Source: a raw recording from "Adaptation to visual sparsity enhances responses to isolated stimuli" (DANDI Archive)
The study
The authors image genetically targeted neurons of the motion-vision pathways in the optic lobe of living, head-fixed Drosophila while the fly views light and dark patterns. They ask how these neurons adapt to stimulus sparsity, that is, whether contrast changes are rare and isolated or dense.

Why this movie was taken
It is one of many recordings collected to compare cell types of the ON (brightening) and OFF (darkening) pathways. Here Mi1 neurons, ON-pathway medulla cells repeated column by column, express the calcium sensor GCaMP6f (file genotype: +;UASGC6f;R19F01) in a female 2-7 days old. Top panel: fluorescence, brighter with more calcium. Bottom panel: difference from each pixel's median over the clip (grey none, white brighter, black dimmer). One optical plane; 13 frames/s (a conflicting rate of 3 is also in the file), 4 raw frames averaged per movie frame, about 0.31 s each. The clip is one minute, starting 3.4 min into a 15 min recording; clip time runs from 0 to 59.69 s. Background was subtracted and images smoothed. Stimulus identity and times, spatial scale and orientation are not recorded. Speckle is photon noise; paired black and white edges may be tissue motion; faint stripes may be stray stimulus light. Nobody chose the clip for its content, so it may be uneventful.

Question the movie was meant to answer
How does calcium in Mi1 neurons change over time and across columns while visual patterns are shown?

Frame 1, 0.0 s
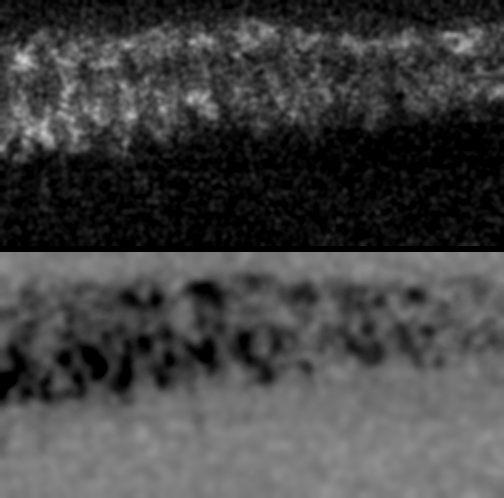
Mi1 neurons repeat once per medulla column, so a sheet of them maps visual space. In other work, photoreceptors inhibit lamina L1 cells when light rises; L1 then releases less glutamate, which relieves inhibition of Mi1. Brain-wide GluClα is needed for this ON response, but GABA acting on Rdl contributes and losing GluClα from Mi1 alone does not abolish it (PMC6845231). Mi1 depolarizes, largely in a graded way, calcium enters, and its terminals release acetylcholine onto T4, the first direction-selective ON cells. GCaMP6f reports that calcium, lagging it by tenths of a second. The experiment asks whether these responses depend on how sparse contrast changes are.

The labelled band is medulla neuropil, where Mi1 processes from neighbouring columns form two brighter strata, joined in places by fainter vertical processes. Mi1 arborizes mainly in layers M1, M5 and M9/10, so the strata are probably two of these, though the unrecorded orientation leaves which ones open.

At this moment Mi1 signal is about a third below its median for the clip, by 29-41% in every part of both strata. The blackest spots, in the stratum bordering the unlabelled tissue, mark the brightest arbors; their fractional loss is no larger. Fine texture fades in proportion and stays in place, which favours low activity over tissue motion. These columns probably view darkness or lie between ON responses, but the stimulus is unknown.

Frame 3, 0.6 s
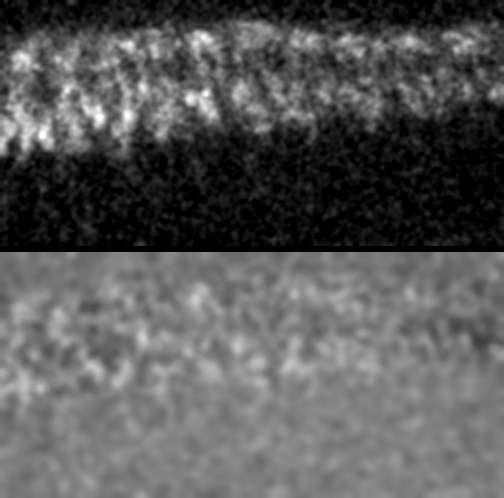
Mi1 neurons across the whole imaged sheet are refilling with calcium together. At 0.3 s both strata are still about 19% below median throughout, half the starting deficit, and by 0.6 s most arbors sit at their median; only columns near the opposite, thinner end remain slightly low.

A rise this fast fits Mi1 depolarization as inhibition driven by L1 lifts, with GCaMP6f smoothing the onset. Because both strata of many columns rise together, the drive was probably shared, such as brightening over a wide area or the end of a dark phase, rather than an isolated spot. If so, T4 would receive more acetylcholine from many columns at once, though release is not seen here. The arbors stay in register and their fine texture strengthens roughly in step with their brightness, so refocusing need not explain much of the rise. Most columns have only regained their typical level, so this is recovery rather than a strong ON peak.

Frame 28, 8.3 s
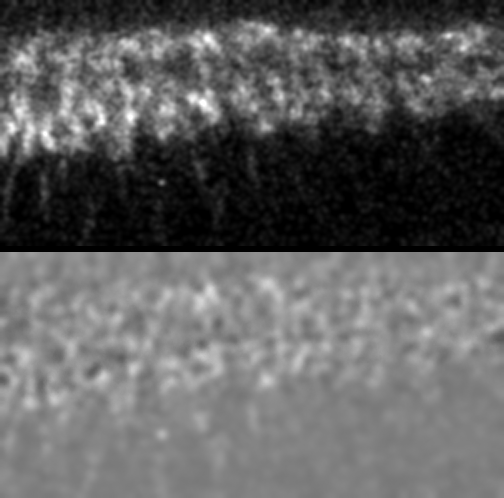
Mi1 calcium has settled mostly between its median and about 18% above it, interrupted by one early shared dip. After rising slightly above median at 0.9 s, both strata fall by about 10-14% at 1.2-1.5 s, most at the thin end, and are back above median by 1.8 s. After that the swings are brief and shared, with mild rises at 3.4, 4.6, 5.8 and 7.7 s and only slight sags between them. No column holds a lasting peak, and no response spreads across the sheet. Because all columns move together, these swings are more than photon noise; small shared changes in visual drive could produce them, as could slight tissue movement, and without stimulus times the two can't be separated.

The clearest anatomical change is that fine Mi1 neurites now stand out, running from the inner face of the band into the dark tissue beyond, at roughly column spacing. A few were faintly visible earlier, so they have not grown. They probably came better into the plane or brightened with the arbors.

These are probably axons linking arbors in different layers, perhaps M5 to M9/10, although cell-body fibres are possible. I earlier called this tissue unlabelled; it is only sparsely labelled.

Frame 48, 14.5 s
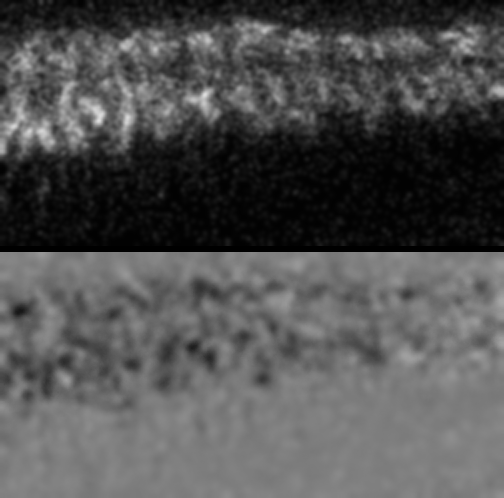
Mi1 neurons lose calcium across the sheet after holding mostly near or slightly above their median, with only short sags, until about 14 s. By 14.5 s both strata are about 14% low: 14-18% in the thick and middle columns, but nearer 10% toward the thinner end, where a few arbors remain close to median. The drop is therefore shared but uneven.

Falling within about half a second, it fits darkening: L1 would release more glutamate, GluClα would hyperpolarize Mi1, calcium entry would fall, and GCaMP6f would unbind calcium over tenths of a second. T4 would probably then receive less acetylcholine from these columns. The less affected columns could be viewing a different part of the pattern, or following slightly later.

Movement through focus is a rival explanation, and the fine neurites beyond the band are mostly lost. But the arbors stay in register, and their fine texture weakens only in proportion to their brightness, whereas blurring would erase texture and leave the mean. Real calcium loss is therefore the better reading here.

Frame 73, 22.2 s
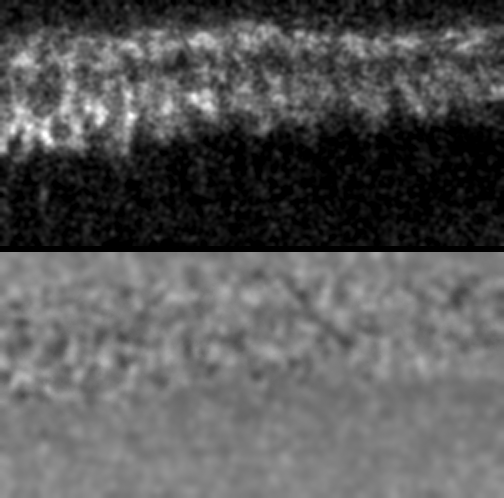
Mi1 columns finish one loss of calcium, refill, and then lose it a second time. The first dip deepens to about 20% at 14.8 s, now including the thin end, and is gone at 15.1 s. After mild fluctuation the second begins at 20.3 s, reaches about 25% by 20.9 s, stays there until 21.8 s and clears almost completely within one frame, by 22.2 s. Darkening lasting about a second would do this: Mi1 stays hyperpolarized, calcium entry stays low, then light restores it, probably lowering and restoring acetylcholine output to T4.

The columns differ in timing as well as depth. At 20.9 s the middle columns have lost about 30%, the thin end less. By 21.8 s the thick end is already recovering while the thin end has reached its own low, 24-30% down. The thin end therefore follows late rather than being spared, as if its columns met the change later or respond more slowly.

The arbors and looped processes keep their positions, and brightness falls without extra loss of fine texture, which argues against simple defocus. A fine neurite beyond the band dims with the arbors, so its visibility may partly follow calcium.

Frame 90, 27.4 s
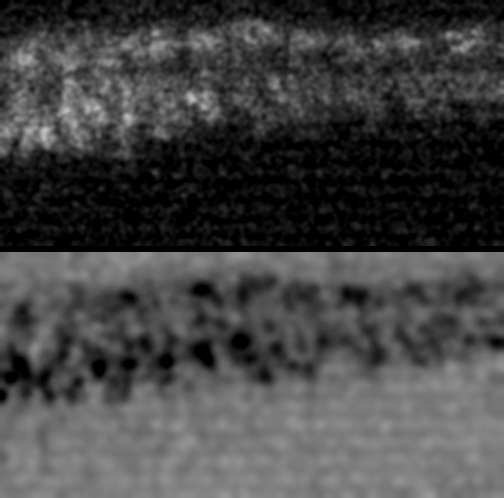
Mi1 neurons lose calcium across the whole imaged sheet, in one of the deepest troughs so far. After a brief rise at 22.5 s, calcium dips modestly at 25.5 s, returns to slightly above median at 25.8-26.5 s, then falls steadily from 26.8 s to about 35% below median at 27.4 s. The thin end and middle columns lose about 40%, the thick end about 30%. The blackest spots along the inner stratum are probably the brightest arbors of individual Mi1 cells, since their fractional loss is no greater than their neighbours'.

The speed and breadth fit renewed L1 inhibition of many columns, which would reduce their acetylcholine output to T4.

Faint stripes, perhaps stray stimulus light, appear abruptly in the sparsely labelled tissue at 25.5 s and persist into this trough, about 1.3 s before the main fall begins. Mi1 might be following a changing pattern rather than full darkness. The arbors shift slightly at 27.1 s but are back in register at 27.4 s, when the loss is larger, so sideways movement does not explain it.

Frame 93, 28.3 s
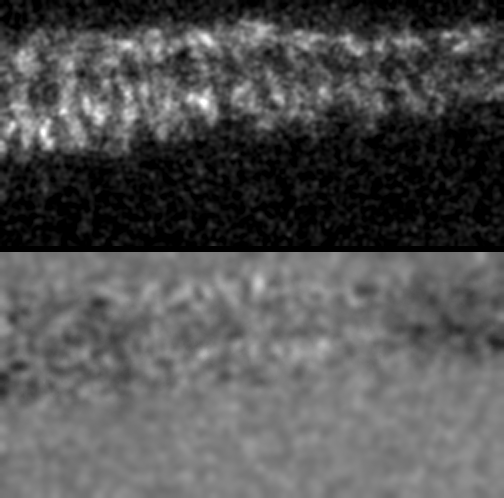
Mi1 columns regain part of their calcium in just under a second, unevenly. At 27.7 s both strata are still nearly 30% below median, at 28.0 s about 20%, and at 28.3 s about 11%. By then the middle columns are almost back at median, the thick end remains about 11% low and the thin end still 20% or more, so those last columns may be seeing a different part of the pattern or recovering later, as they did at 21.8 s. Release from inhibition driven by L1 could drive this refilling, probably restoring acetylcholine output to T4.

The arbors shift slightly at 27.7 s, breaking up some of the deep spots, but at 27.4, 28.0 and 28.3 s they lie in register, so the trough and its recovery are mostly a change in brightness rather than position. The faint stripes have already vanished at 27.7 s, while calcium is still far down; if they are stimulus light, the display changed just before the recovery, though its polarity can't be inferred.

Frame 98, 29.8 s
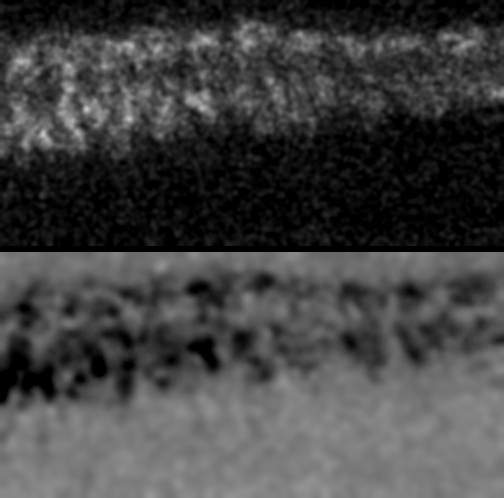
Mi1 neurons lose calcium again before finishing their recovery, and the loss runs progressively along the retinotopic sheet. The thin end keeps refilling until 28.9 s, when it is still about 10% low, so its lag at 28.3 s was later, incomplete recovery. Meanwhile the thick end is already slipping, to about 15% below median at 28.9 s and 25% at 29.2 s, with the middle's outer stratum following more slowly. By 29.8 s every region of both strata is 33-43% low.

At 29.5 s one middle column dims in both strata and along the process joining them, as expected if a single Mi1 cell hyperpolarizes along its length and calcium entry falls in all its arbors. Slight tissue shifts at 28.9-29.2 s do not explain the loss, because at 29.5 s the arbors are in register and still a quarter down.

Because the thin end both recovered and declined later, a dark edge may be crossing visual space, bringing L1 inhibition to successive columns. Different response kinetics could also produce this order; weaker signal cannot, since the order holds for fractional change. T4 would probably lose Mi1 acetylcholine in the same sequence.

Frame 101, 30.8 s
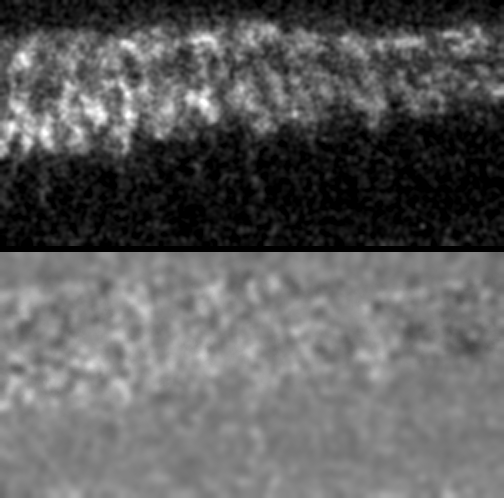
Mi1 neurons refill with calcium over about a second, in two steps, ending slightly above median through the thick and middle parts of the sheet. From a nearly uniform loss of about 37% at 29.8 s, the deficit halves to about 19% by 30.2 s, with the outer stratum recovering further than the inner. It then pauses, still 17-20% across most of the band and 31% in the thin end's inner stratum at 30.5 s, before most columns jump to median or above at 30.8 s, leaving the thin end a few percent low.

Release from inhibition driven by L1 could drive this, probably restoring acetylcholine output to T4. Arbors of the same Mi1 cells may recover calcium at different rates in different layers, though slight tissue shifts at 30.2 and 30.5 s could contribute to that difference.

The thin end is again last, as in the loss, which leaves open a moving edge, uneven visual drive or slower local kinetics. The fine neurites reappear with the arbors, through returning calcium, better focus or both.

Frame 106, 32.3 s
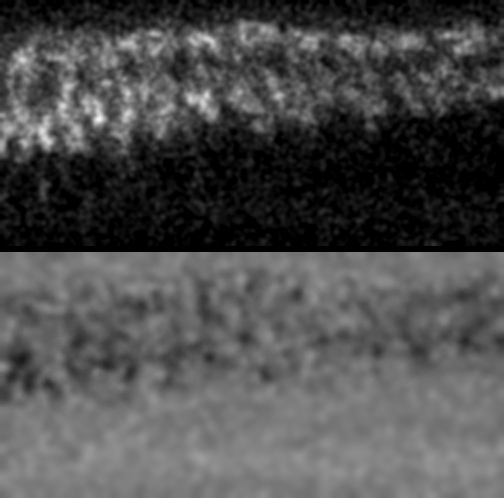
Mi1 neurons hold calcium near its median only briefly, then lose it again. At 31.1 s most columns are at median, at 31.4 s they sag by about 9%, the thin end by about 15%, and by 31.7 s they have nearly recovered. From 32.0 s both ends and the middle decline together, and by 32.3 s the deficit is 16-20% across most of the sheet and deepest, nearly 30%, in the thin end's inner stratum. Renewed L1 inhibition would do this, probably reducing acetylcholine release onto T4 from most columns.

The middle now loses about as much as the thick end, and all regions start down within a frame of each other, so this dip offers no support for a single dark edge sweeping the sheet. The thin end may be deeper because it had not fully recovered, or because it views a different part of the pattern. The main arbors keep their places, and fine texture is at least as well preserved as brightness.

Dips at 27.4, 29.8 and now 32.3 s lie roughly 2.5 s apart, hinting at a repeating stimulus or rhythmic movement, but three are too few to decide.

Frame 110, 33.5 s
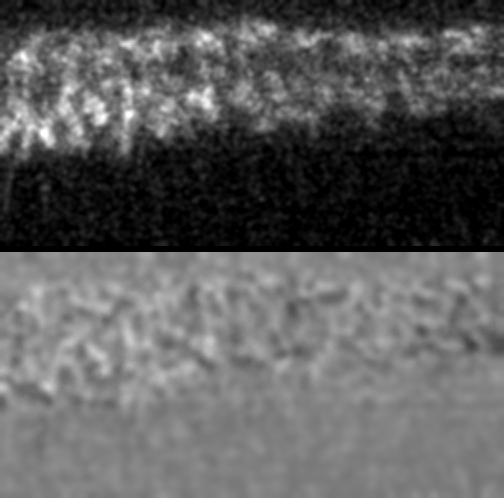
Mi1 neurons in the thick part of the sheet refill with calcium within about 0.6 s, while those at the thin end lag. By 32.6 s the outer stratum at the thick end is near median, but the inner stratum and middle columns are about 10% low and the thin end's inner stratum 23% low. By 32.9 s the thick and middle columns are slightly above median. A second, shorter dip then takes every region down at 33.2 s, by about 11% overall and 25% in the thin end's inner stratum, before calcium is mildly high at 33.5 s, with only that inner stratum still slightly low.

Lifting and brief return of inhibition driven by L1 would produce this, probably making acetylcholine output to T4 waver before recovering. The thin end's columns, late again, may view a different part of the pattern or have slower kinetics.

The tissue shifts slightly at 33.5 s, with paired edges along the band's inner border, so part of this last change may be motion. At 33.2 s, however, the arbors are in register, so the dip itself is not sideways movement.

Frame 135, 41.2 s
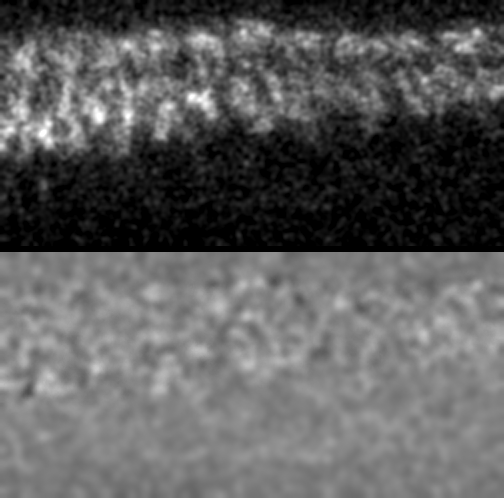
Mi1 neurons return to a mostly steady state, with calcium near or slightly above median across the sheet, but with two brief shared events. The thin end, still low at 33.8 s, has caught up by 34.8 s, so its low patches were delayed recovery rather than lasting silence. At 37.8 s every region brightens together to about 22% above median, the highest level so far, for a single frame. At 39.1 s all regions fall by about 18%, nearly recover by 39.4 s and overshoot to about 17% above median at 39.7 s. Brief lifting and renewal of L1 inhibition could cause both, transiently raising and lowering acetylcholine release onto T4, though one-frame events could also come from movement in depth.

The roughly 2.5 s rhythm I suggested does not persist: arbors are at or above median around 34.8, 37.5-37.8 and 40.0 s, when dips would have been due. The earlier cluster probably reflected a particular stretch of stimulus or a bout of movement.

The fine neurites stand out at 40.0 s and are less distinct at 41.2 s although the arbors are equally bright, so focus affects their visibility as well as Mi1 calcium.

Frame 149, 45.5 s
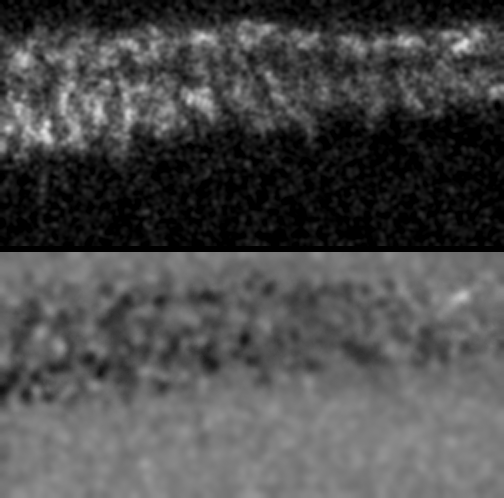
Mi1 neurons hold calcium near its median for almost four seconds, then lose it across nearly the whole sheet within about 0.6 s. From 41.8 to 44.9 s the departures are small, mixed and short-lived. At 42.5 s the tissue jumps sideways, producing strong paired edges throughout the band, yet Mi1 brightness does not drop; sideways movement alone therefore does not make a trough. By 45.5 s both strata are about 23% low, most in the inner stratum of the middle and thin columns and least in the thin end's outer stratum. Renewed L1 inhibition would do this: GluClα hyperpolarizes Mi1, calcium entry falls, and T4 probably receives less acetylcholine.

One outer-stratum arbor at the thin end rises above median, perhaps a column viewing a brighter patch, though a small local shift could do the same.

The main arbors are in register, and their fine texture falls less than their overall brightness, which favours real calcium loss over blur. An oblique process in the middle has become clearer, so the plane may still have moved slightly.

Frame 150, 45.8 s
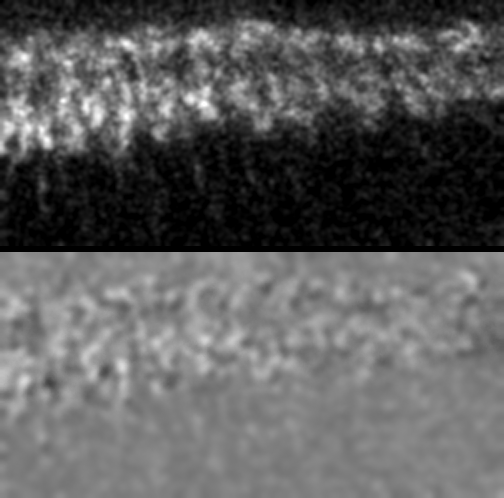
Mi1 neurons across nearly the whole sheet regain their signal within one frame, about 0.3 s, so the 45.5 s trough lasted only about two frames. Both strata now sit at or slightly above median, with the thin end just reaching it and residual low spots mainly in the inner stratum at the thick end. Lifted L1 inhibition could do this: GCaMP6f brightens quickly when calcium enters, and T4 would probably regain acetylcholine from many columns at once.

The anatomy also changes a little. The tissue shifts slightly, fine neurites reappear beyond the inner face, the oblique process in the middle is mostly lost, and the bright outer-stratum arbor at the thin end changes shape. That arbor was therefore probably displaced rather than responding to a brighter patch. A brief excursion in depth may have added to the trough, but the arbors were in register during it and kept their fine texture, and a sideways jump three seconds earlier cost no brightness. The cause stays open, with calcium loss at least as likely as movement.

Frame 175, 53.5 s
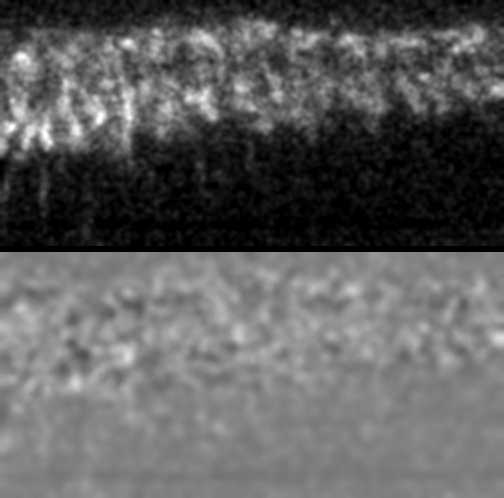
Mi1 neurons pass through two brief shared losses of calcium and recover from each. Between 46.2 and 50.2 s the sheet mostly wavers around its median, slightly low at 47.1 s and mildly high at 47.4 s. At 50.8 s both strata are about 17% low from end to end. By 51.1 s the thick and middle columns have largely recovered while the thin end remains 17-18% low, and from 51.4 to 52.0 s all are near median. At 52.3 s a second dip, about 13%, covers most of the band; again the thick and middle parts recover first, leaving the thin end about 20% low at 52.6 s. By 53.5 s both strata are slightly above median.

Each dip forms and clears within about a second, as brief hyperpolarization of Mi1 through L1 and GluClα would, with T4 probably losing and then regaining acetylcholine. The thin end's lag, seen after earlier troughs too, suggests later visual input or slower kinetics there.

Focus may still contribute: at 53.5 s a process joining the strata and the fine neurites sharpen as the signal returns. The sparsely labelled tissue is slightly brighter at 51.1 s while the arbors remain dim, so stray light, if that is the cause, does not simply track Mi1 excitation.

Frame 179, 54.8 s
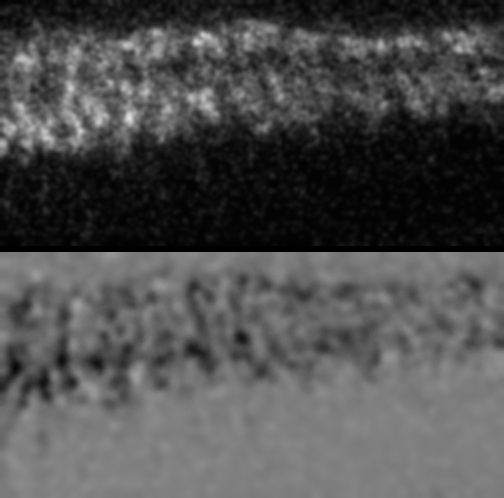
Mi1 neurons lose calcium across nearly the whole sheet, mostly within the last 0.3 s. Until 54.5 s the columns only flicker within about 8% of median. By 54.8 s both strata are about 19% low, almost equally from the thick end to the thin end, with the blackest spots at the bright arbors of the thick end's inner stratum. Some vertical processes linking the strata dim along much of their length, as expected if individual Mi1 cells hyperpolarize through L1 and GluClα and calcium entry falls in all their arbors. T4 would then probably receive less acetylcholine.

Movement accounts for part of the local pattern. In the thick part, one vertical process now lies slightly toward the thin end, with a deficit where it used to be and a weaker gain beside it, so these linear losses cannot all be read as emptied cells. The fine neurites are also mostly lost. Still, a sideways shift this small leaves average brightness unchanged, so either real calcium loss or movement in depth must add to it.

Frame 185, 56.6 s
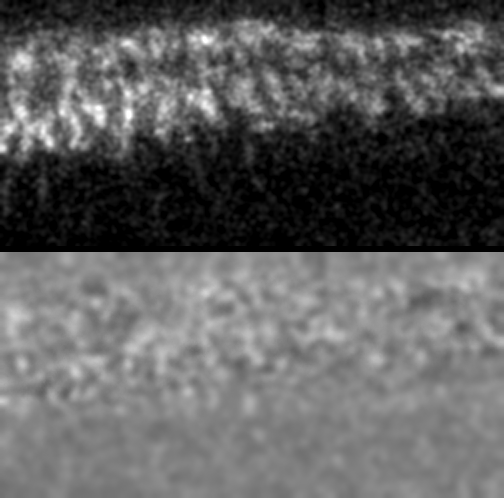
Mi1 neurons stay low in calcium for about a second, then refill across the sheet to slightly above median. The trough is deepest at 55.1 s, about 24% and including the thin end, and stays near 19% at 55.4 and 55.7 s, when the thick end has begun to recover but the thin end remains about 25% low. By 56.0 s most thick-end arbors are near median while inner-stratum patches in the middle lag; by 56.6 s these have recovered too. Lifted L1 inhibition could produce this graded refilling, probably restoring acetylcholine output to T4, with the later columns delayed by a different local input or slower kinetics.

Movement is superimposed. The tissue swings back toward the thick end at 55.1 s, lies in register at 55.4 s and shifts toward the thin end again at 55.7 s, which is why the linear deficit along the thick-end process fades and returns. Because the arbors are in place at 55.4 s and still about a fifth down, sideways shift cannot explain the trough. Real calcium loss is the simpler reading, though the returning fine neurites at 56.6 s keep movement in depth possible.

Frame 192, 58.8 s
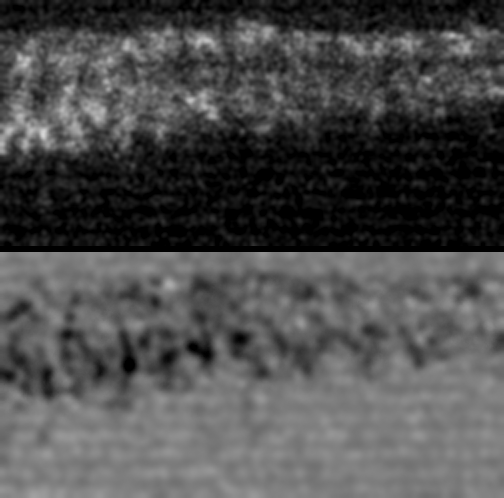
Mi1 neurons stay near or slightly above their median calcium until 58.2 s, apart from a slight sag at 57.2-57.5 s, then lose it in about 0.6 s. At 58.5 s both strata are about 11% low, the middle columns most (14-17%) and the two ends about 8-11%. By 58.8 s the loss is about 22% and spans the band, again slightly larger in the middle, with the blackest spots at bright arbors and short vertical processes of the thick end's inner stratum. Mi1 hyperpolarization through L1 and GluClα could cause this, probably cutting acetylcholine release onto T4.

The faint stripes switch on at 57.8 s and persist into the loss; in the 25.5-27.4 s episode they also appeared about a second before calcium fell. If they are stimulus light, a display change may have triggered both. Added light should excite Mi1 centres, so darker local patches or surround inhibition would be needed.

The thick-end process dims without a matching gain beside it, unlike at 54.8 s, which argues against sideways shift, although the tissue moves slightly across the band. The arbors look a little softer and the fine neurites are lost, so some defocus remains possible.

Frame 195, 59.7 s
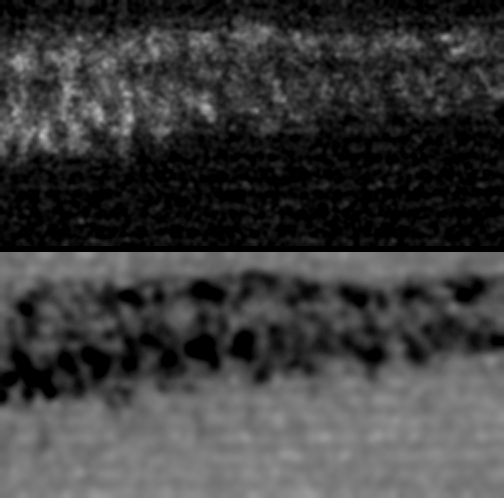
Mi1 neurons keep losing calcium to the end of the clip, and the trough that began after 58.2 s becomes the deepest here. The loss is about 28% at 59.1 s, greatest in the middle columns, 39% at 59.4 s and 47% at 59.7 s, when it covers both strata and is largest, above 50%, at the thin end. The blackest spots deepen in place where arbors are brightest, but dimmer neighbours lose at least as large a fraction, so many Mi1 cells empty together.

The fall lasts about 1.5 s without levelling off, probably longer than GCaMP6f needs to report one brief calcium drop, so L1 inhibition through GluClα may be sustained or growing. T4 would probably keep losing Mi1 acetylcholine. Recovery is not recorded.

No bright edges match the losses, and at 59.7 s fine texture has faded only as much as overall brightness, so thick-end vertical processes remain resolved even as the band dims. That makes simple defocus unlikely, though a slow shift in depth remains possible. The stripes flicker but persist to the last frame.

